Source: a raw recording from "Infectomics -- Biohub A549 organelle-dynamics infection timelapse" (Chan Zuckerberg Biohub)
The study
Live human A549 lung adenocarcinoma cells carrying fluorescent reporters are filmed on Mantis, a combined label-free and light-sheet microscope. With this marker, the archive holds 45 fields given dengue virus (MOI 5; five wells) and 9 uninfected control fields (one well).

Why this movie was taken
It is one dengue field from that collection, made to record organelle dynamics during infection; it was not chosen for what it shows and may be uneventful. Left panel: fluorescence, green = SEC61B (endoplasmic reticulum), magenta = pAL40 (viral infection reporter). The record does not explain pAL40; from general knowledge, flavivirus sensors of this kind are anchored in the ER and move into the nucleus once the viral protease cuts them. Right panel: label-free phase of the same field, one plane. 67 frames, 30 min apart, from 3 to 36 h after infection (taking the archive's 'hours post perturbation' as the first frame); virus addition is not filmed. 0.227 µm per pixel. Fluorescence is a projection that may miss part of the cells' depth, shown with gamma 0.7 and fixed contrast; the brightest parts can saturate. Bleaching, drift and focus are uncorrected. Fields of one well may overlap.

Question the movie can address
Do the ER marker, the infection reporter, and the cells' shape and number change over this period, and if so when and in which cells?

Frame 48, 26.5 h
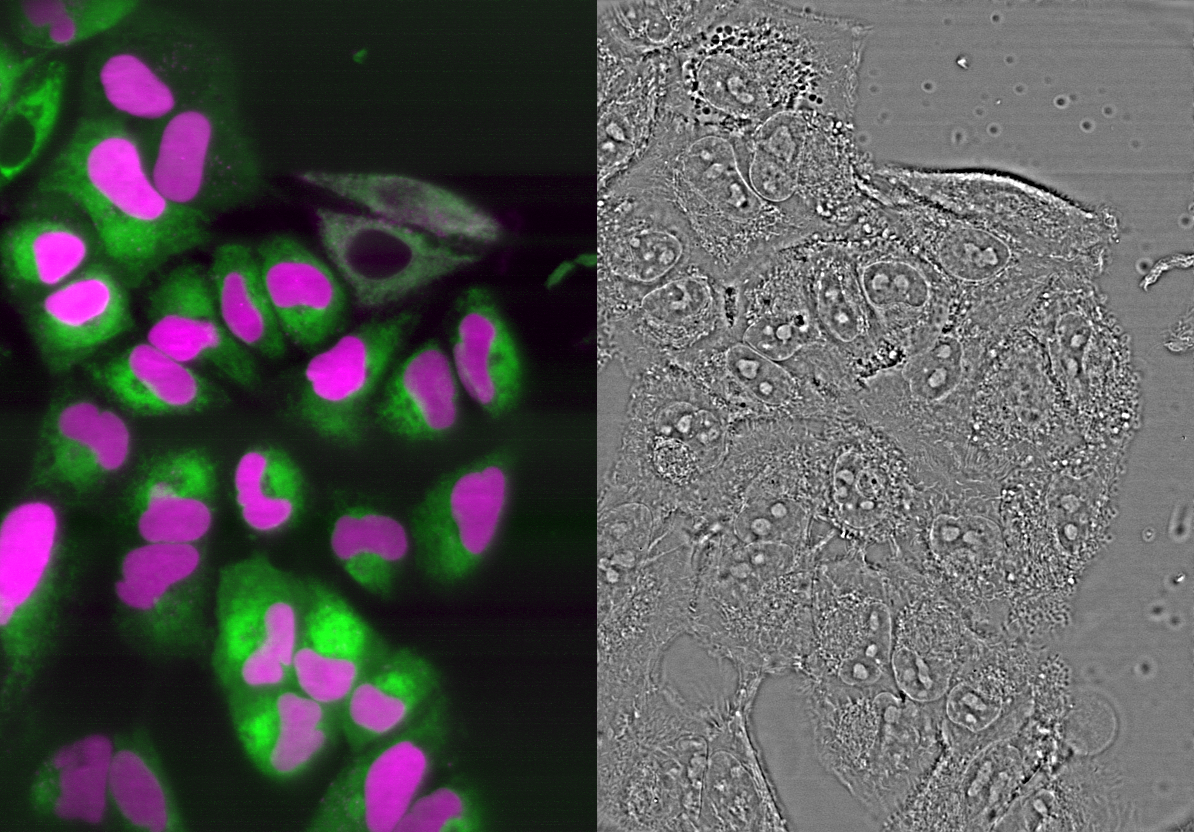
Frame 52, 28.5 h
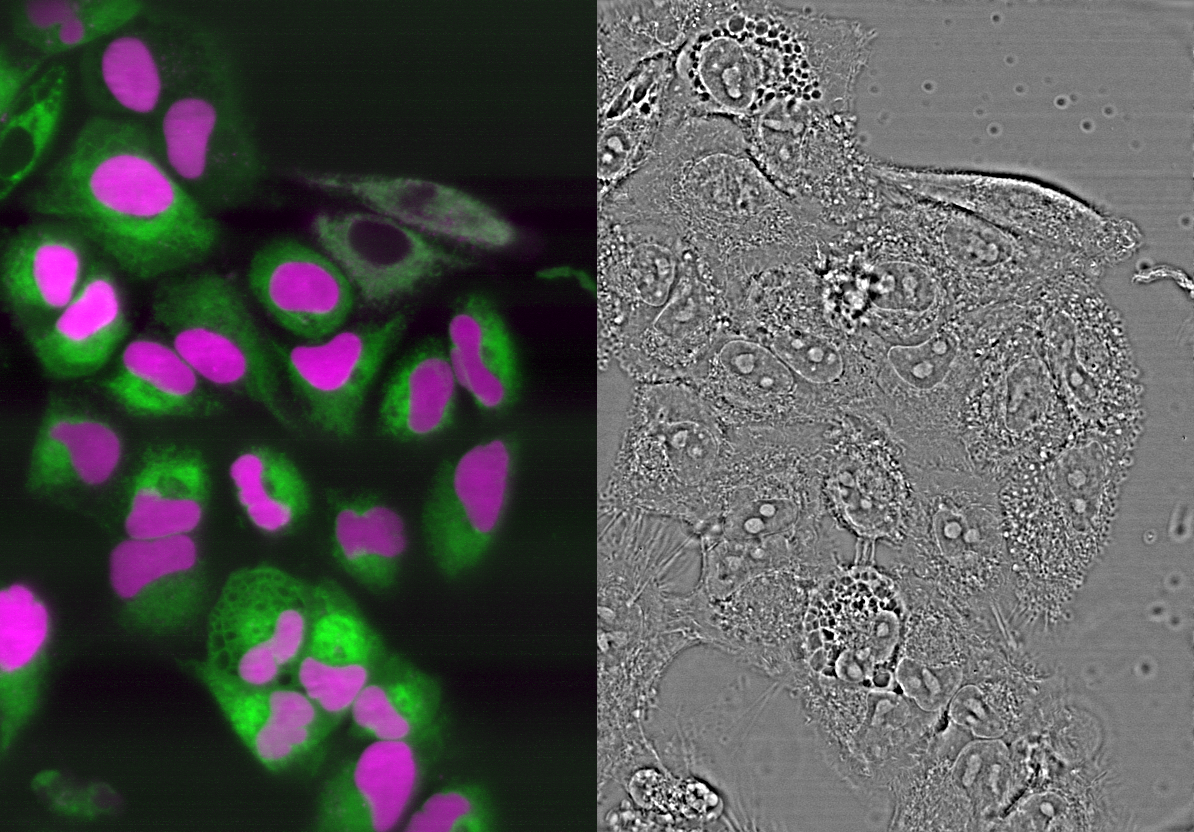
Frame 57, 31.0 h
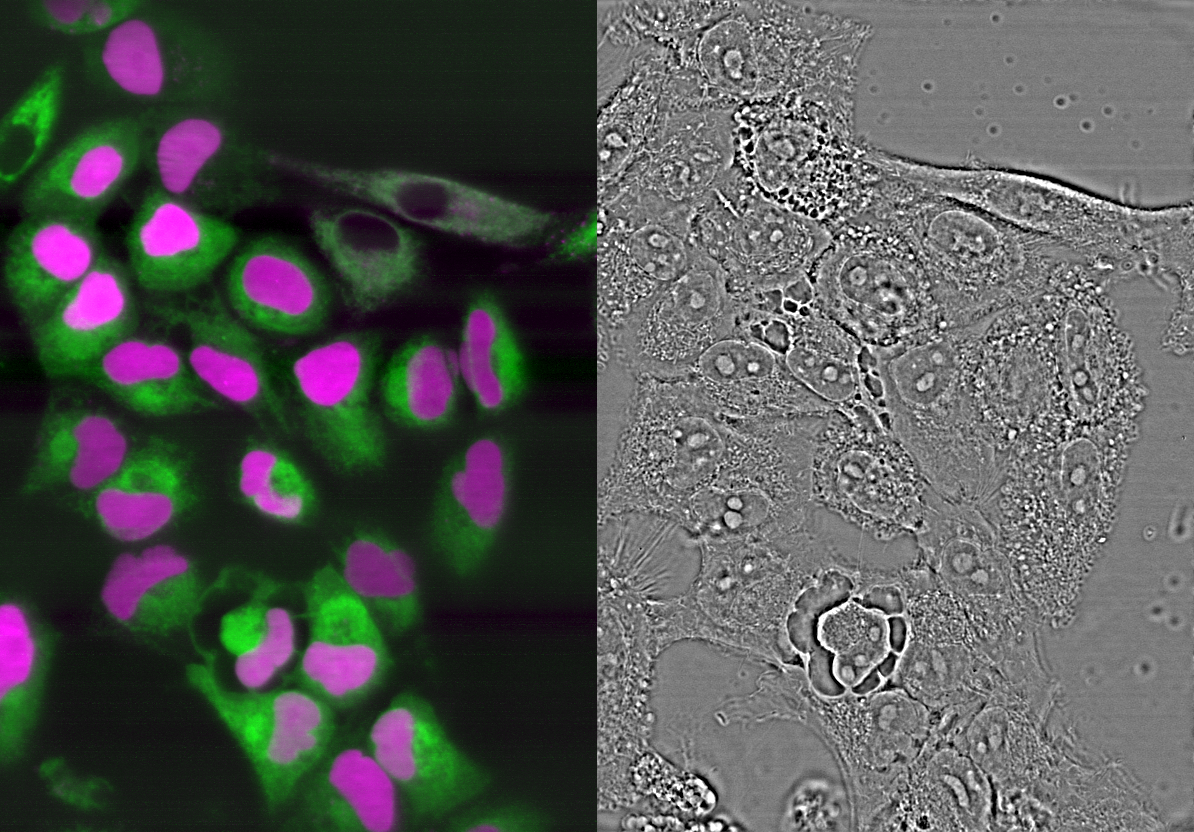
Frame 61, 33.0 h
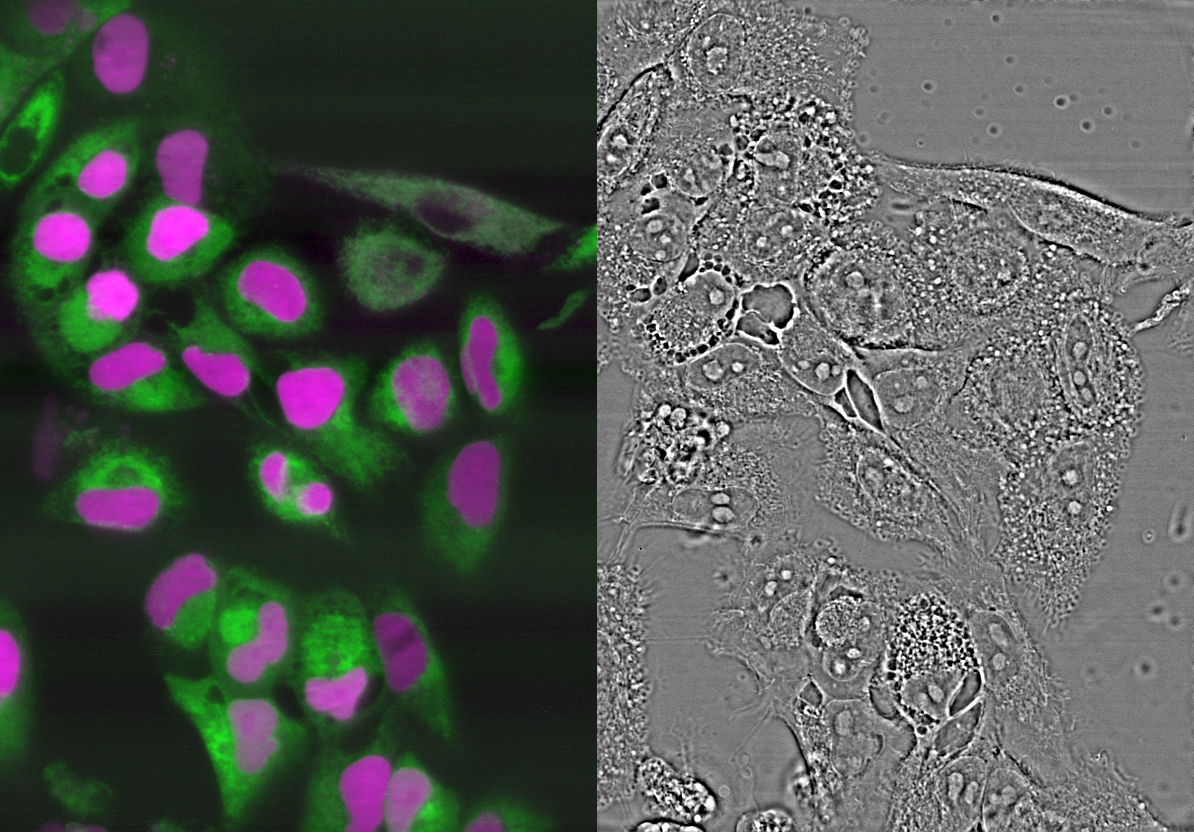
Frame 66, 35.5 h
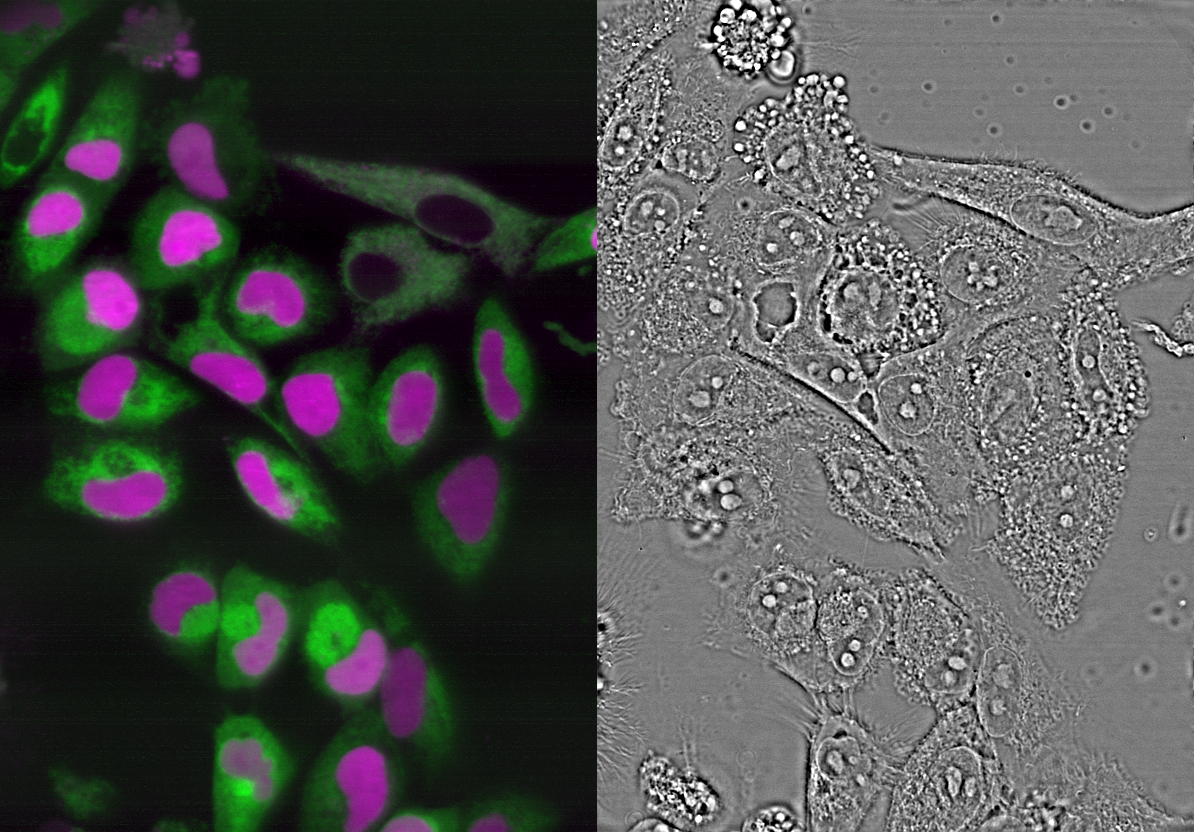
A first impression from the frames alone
Vacuolation seems to pass from cell to cell, one neighbour at a time. Frames: in the upper chain, phase-dark vacuole rings fill the top cell at about 26.5-29 h. They then fill the cell below it from about 30-30.5 h to 33 h, and the central island cell most clearly at 34-35.5 h. Each ring clears as, or soon after, the next one forms. In the lower group the left cell swells at about 27-32.5 h, and its right-hand neighbour at 31.5-33.5 h. The notes treat these as separate cells, but the order follows contact. Inference: a local signal may move between neighbours, such as released virus, danger signals, a shared ion or osmotic stress, or engulfed debris. Staggered intrinsic timers or chance could give the same order. A left-hand island cell at 32-33 h and the sensor-silent upper left cell at 27-29 h also vacuolate, so the pattern is not a clean line.

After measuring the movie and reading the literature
Cells fill with bubbles; no relay detected
In four dengue-treated fields, single cells filled with fluid-like bubbles for hours, and 13 of 21 scored cells had lost them by the end of filming; among the 20 usable for a timing test, nearby cells were no closer in time than shuffled ones, so passing from neighbour to neighbour is not supported, although a weak effect is not excluded.

No test here can show what triggers the vacuoles, and the neighbour test that was possible came out against a relay.

From about 26 h, seven scored cells of this dengue field fill with phase-dark round vacuoles. The first reader's order is right: top cell 26.5 h, cell below 30 h, central island cell clearly at 33.5-34 h; lower-left cell 27 h, its right neighbour 31.5 h. Discs following the cells show rise and fall, 2 to 17% dark pixels in the top cell and 1 to 18% in the lower left. Phase is one plane, so vacuoles could leave focus, and the ER projection may miss depth. But holes appear in both channels in the lower pair, so neither projection nor phase halo alone produced them; the other cells rest mainly on phase.

Three of seven cells start within 1 h, two of them about 126 µm apart. A cell touching the top cell and the one below divides instead, and its lower daughter forms no ring by 36 h. In B3 one cell fills at about 22-25.5 h and clears; none of its roughly four neighbours forms a ring in the next 10.5 h. Pooling 20 onsets from A4, B2 and B4, 12 nearby pairs differed by 5.17 frames against 5.35 in shuffles (p=0.43); planted waves were detected (p=0.002 at 230 px). A4 and B2 alone lean toward closer timing (p=0.25, 0.18 at their respective thresholds), B4 leans away. Scoring was by eye and not blind, so a weak local effect remains possible.

Vacuolation appeared in 4 of 4 dengue fields opened; massive rings appeared in 0 of 2 uninfected fields of a single well. An infection-associated response on each cell's own schedule is the simplest explanation, but this is inference. The top pair share low SEC61B and equal sensor signal and may be relatives. One of seven cells has no visible sensor, so infection of every vacuolated cell is not shown.

By eye 13 of 21 cells lost their vacuoles by the last frame; eight did not or deteriorated. The lower-left cell's vacuoles merge into a few huge ones around the nucleus and are gone about 6 h after onset, with the cell attached at 36 h. The top cell clears and dies about 5 h later.

The nearest paper opened reports transient vacuolation, focal around lysed cells, for BK polyomavirus; Zika vacuolation is also known. The record has no paper. SEC61B cannot separate dilated ER from swollen endosomes. Blind scoring of all 45 fields and a luminal ER or dextran marker would decide.

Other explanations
1. Signal or released virus moving between neighbours. For: touching pairs in A4, B2 and B4 (about 1 h apart), and the non-significant leaning in A4 and B2. Against: pooled null, near-simultaneous distant starts, skipped cells, B3. About 15% as a contributor in some pairs.
2. Shared ancestry or infection history. For: top and below share low SEC61B (54, 57; the other six cells measured 89-174) and equal sensor (172, 173). Against: lineage unknown; the lower-right cell divides at 24.5 h and the lower pair are not immediate sisters. About 35% as an extra factor for the top pair; overlaps with the main explanation.
3. Debris or local uptake from a dying neighbour. For: a corpse lies on the central cell 6 h before its clear ring. Against: no corpse seen touching the top, lower-left or B3 cells before they start; off-field or out-of-plane debris cannot be excluded. About 10% for single cells.
4. Well-wide osmotic, light or handling stress. Against: both controls lack rings and fields start at f38-54; only one control well. About 5%.
5. Origin: dilated ER, or endo-lysosomes with ER squeezed between. SEC61B outlines the holes in either case. Cannot tell.
The percentages are not exclusive.

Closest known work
Nearest opened: PMC11581322 (passages), BK polyomavirus in kidney cells. Same: transient vacuolation of a fraction of cells, with late vacuolation mainly in direct neighbours of lysed cells. Different: DNA virus; endo-lysosomal vacuoles from massive uptake; here no neighbour effect is detected. Left as new: only reversible vacuolation seen in single dengue-treated A549 cells, without an organelle identity.
PMC7508361 (passages): Zika in myoblasts, paraptosis-like vacuolation; cites Monel 2017 (PMC5470047, not opened) for Zika-induced massive vacuolation. No neighbour timing in the passages read.
PMC9640912 (passages): live ER plus protease sensor in dengue, translocation from about 8 h; searches within it for 'vacuol' and 'neighbor' returned none.
PMC8121593 (abstract): dengue vacuolates monocytes. PMC9555206 (abstract): Zika vacuoles in neural progenitors. PMC10790754, PMC7891116 (abstracts): rotavirus signalling to neighbours, not vacuoles.

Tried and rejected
Whole-field dark area as an event counter: mixes in corpses, edges and mitoses; kept only for the infected/control contrast. One control also rises late by this count (about 5,000 to 8,000-12,700 px after f58), where rounded cells are seen.
Automatic onsets from heat-map peaks: merged over moving cells and edges; replaced by eye-scored onsets.
Backward nucleus tracking for sensor timing: jumped or lost cells, so delay after sensor entry is untested.
Traces of the lower-right and sensor-silent cells: contaminated.
In B2 the cell between two events was treated as unaffected, but it shows some dark spots around its nucleus at f50-52; it is doubtful evidence for a skipped cell and was not scored.
Small dark vacuoles also occur in a few cells before 13 h, so only massive rings are counted.

